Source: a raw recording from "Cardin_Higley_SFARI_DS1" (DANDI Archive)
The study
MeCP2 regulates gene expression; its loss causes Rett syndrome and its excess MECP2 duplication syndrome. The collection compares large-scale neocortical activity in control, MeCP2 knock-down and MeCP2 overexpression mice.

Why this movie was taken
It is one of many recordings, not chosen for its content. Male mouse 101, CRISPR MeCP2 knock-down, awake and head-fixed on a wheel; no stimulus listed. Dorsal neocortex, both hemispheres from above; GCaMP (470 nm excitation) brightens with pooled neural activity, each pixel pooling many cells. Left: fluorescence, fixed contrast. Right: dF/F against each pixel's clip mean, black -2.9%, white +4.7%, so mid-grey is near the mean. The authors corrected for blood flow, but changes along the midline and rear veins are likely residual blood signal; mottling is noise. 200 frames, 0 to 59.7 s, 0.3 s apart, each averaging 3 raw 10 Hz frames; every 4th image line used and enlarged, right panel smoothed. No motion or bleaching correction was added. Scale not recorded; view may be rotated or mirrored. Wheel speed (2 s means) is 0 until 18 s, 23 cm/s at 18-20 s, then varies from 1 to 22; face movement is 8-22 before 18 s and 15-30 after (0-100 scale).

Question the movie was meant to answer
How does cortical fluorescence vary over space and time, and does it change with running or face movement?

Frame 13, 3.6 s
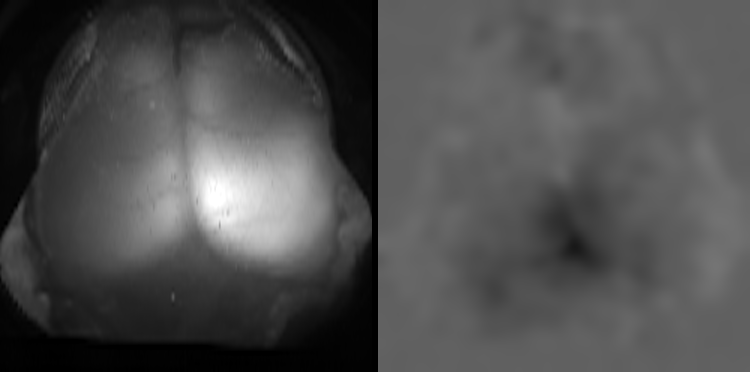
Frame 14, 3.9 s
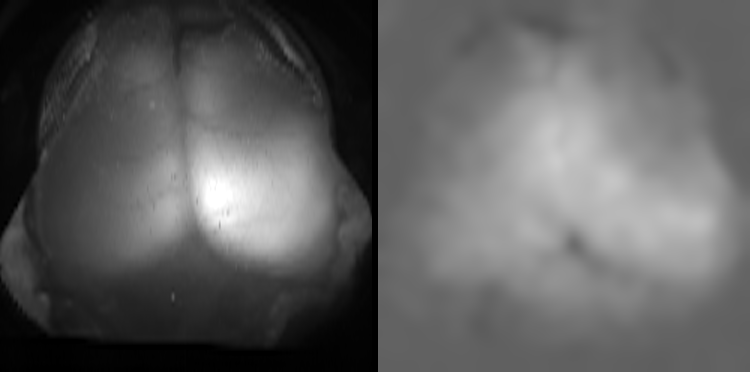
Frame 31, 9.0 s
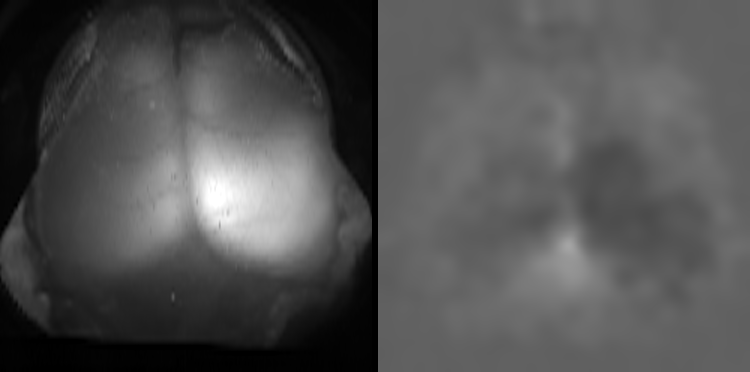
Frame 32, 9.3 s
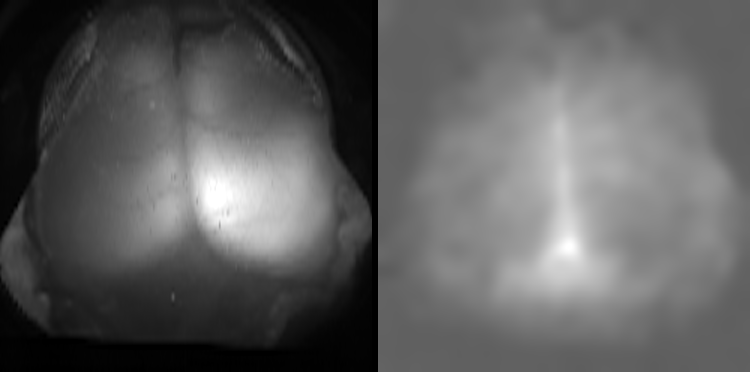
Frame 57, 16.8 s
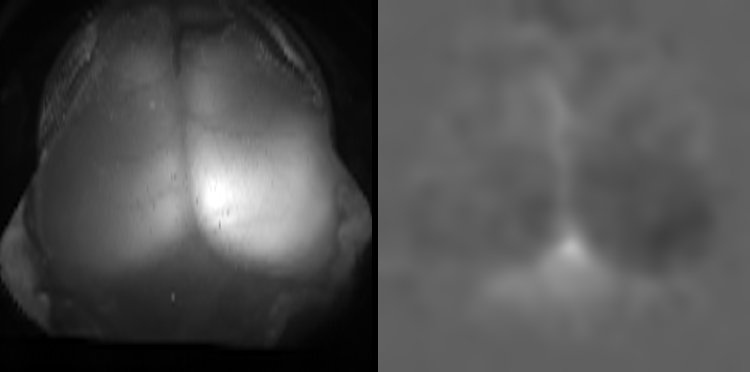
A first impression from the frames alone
Three larger bilateral rises start in one step from a rear-cortex dip. Seen: rear cortex is low at 3.3-3.6 s (mostly medial), 9.0 s and 17.1 s (wider in the strongly labelled hemisphere), and each is followed within one 0.3 s step by a bilateral rise at 3.9, 9.3 and 17.4 s. Established: synchronised cortex can pass through brief silence before many neurons fire together. Inference: the dip may be a pause that primes recruitment, in awake cortex. Caution: rear cortex is low for much of 11.7-17.1 s, so dips also occur without an immediate large rise, and there are only three cases.

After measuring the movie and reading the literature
Small rear-cortex dips before three larger brightenings
In one clip of a resting mouse the rear cortex was low just before 3 of 3 larger two-sided brightenings, but comparable resting brightenings in other clips showed no such pattern (3 of 12 started from a relatively low rear cortex, the number chance predicts), so a 'pause that primes the burst' is not shown.

The tests that would decide the interpretation, namely burst-triggered averages over the full 10 Hz recording, the reflectance channel and a field potential, could not be run. The replication test that could be run came out against a general rule.

While the mouse sat still, three larger brightenings swept both hemispheres, and rear cortex was low before 3 of 3. In the strongly labelled hemisphere it stood at roughly -0.3 to -0.8% before peaks of +2.5 to +4.3%; the undamped fluorescence gives the same numbers. Motion is negligible and no frames repeat. Three-frame averaging cannot create a preceding dip, but hides anything shorter than 0.3 s. Within this clip the timing is unlikely by chance: p=0.02 by rotation, 0.006-0.022 with random triplets, for events chosen after viewing.

Several measurements narrow this. The dips differ in shape: a long trough already recovering, a drop over 0.6-0.9 s, and the end of a six-second decline. As a change from a few seconds earlier they are unremarkable (percentiles 38, 25, 16). Only 3 of 13 equally low rest frames lie within 0.6 s of a large onset, and a smaller rise at 14.7 s had no dip. Removing vein signal takes p to 0.22, though veins carry scattered cortical light. The third event immediately precedes running.

In four other clips, 3 of 12 amplitude-matched resting rises started with rear cortex low relative to front, as chance predicts (mean percentile 51, p=0.54); without run onsets, 2 of 9. An added dip of -0.25% would have been detected by this rear-minus-front test (p=0.012), but -0.15% would not. All three cases come from one mouse. Against my reading, a looser event definition found cortex low before rises in several clips (p=0.001-0.05), but mostly in front cortex, with rear residuals not lower. Starting from a low level may thus be common, partly because choosing steep steps favours it, without a rear-specific pause.

I conclude that these are most likely ordinary troughs of ongoing bilateral fluctuation, possibly with residual blood signal. That fluctuation, strongest near the midline in awake mice, is known (PMC6510533). The nearest precedent for a pause is deactivation about 250 ms before hippocampal ripples in sleep and anaesthesia (PMC7096182); in awake mice elevation, not a dip, was reported before ripples (PMC9876570). The record does not mention this, and no source paper was found. What is seen is three dips in one clip; silence, priming and neural cause are untested, and nothing here concerns MeCP2.

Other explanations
1. Residual blood signal or imperfect correction contributing, about 0.15. For: sinus and midline co-vary with rear cortex at rest (r 0.48, 0.64) and regressing them removes significance (p 0.22). Against: in frames 52-58 the dark patch fills labelled cortex while veins are bright. Vein pixels carry scattered cortical light, so the regression may remove real signal. The uncorrected reflectance needed to decide is not available.
2. A real reduction of posterior activity that promotes the rise, about 0.12. For: 3 of 3 here, p 0.006-0.02; partial agreement in mouse 112. Against: different dip shapes, dips without rises, 3 of 12 elsewhere. A -0.15% effect would be missed (p=0.11). A rule specific to this mouse cannot be excluded: its other clip offers only two run-onset rises.
3. Relaxation after the previous event, counted within the best explanation, mainly event 3: rear slopes -0.14 and -0.09%/s. Against for event 2: about 0.5% falls in the last 0.6-0.9 s.
4. Motion, repeated frames or display damping, under 0.03. Averaging three raw frames cannot create a dip before a rise, since it mixes rise into the previous bin only upward, but it hides any dip shorter than 0.3 s and limits onset order. The excerpt's mean sets the zero, not the relative drop.

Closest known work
Nearest: PMC7096182 (passages opened): about 250 ms before hippocampal ripples most neocortex transiently deactivates and then strongly activates, retrosplenial and visual areas prominently. Same: posterior-medial dip then broad rise. Different: sleep or urethane, ripple-triggered averages, shorter time scale. What would be new is the same sequence in awake rest before spontaneous bursts, and that is not established here.
PMC9876570 (passages opened): awake mice, voltage elevated before ripples and deactivated during/after, strongest in agranular retrosplenial cortex. Same: awake, posterior-medial. Different: opposite order, no burst alignment.
PMC6510533 (passages opened): bilateral fluctuations without overt movement in awake mice, strongest near the midline. Same: the ordinary background proposed here. Different: no pre-rise dip analysis in the passages read.
PMC10592480 (passages opened): bilaterally symmetric fluctuations at rest in awake mice. Different: mainly anterior; no dip-before-burst claim in the passages read.
PMC5582872 (abstract only): UP/DOWN alternation under anaesthesia. Same: quiet then active. Different: anaesthetised rats, spiking.

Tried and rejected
Display damping as cause of the asymmetry: left panel agrees. Motion. Rear-specific residual dip across movies: wrong sign in several. Phase-randomised selection null: data not deeper, but unfair to bursty traces. First dip-rise map correlations shared baseline frames, so were repeated. First injection control used only mouse 112 and a different event list; replaced by injection into the same 12 events. NOT RUN, data unavailable: burst-triggered averages over the full 10 Hz recording, reflectance channel, field potential.

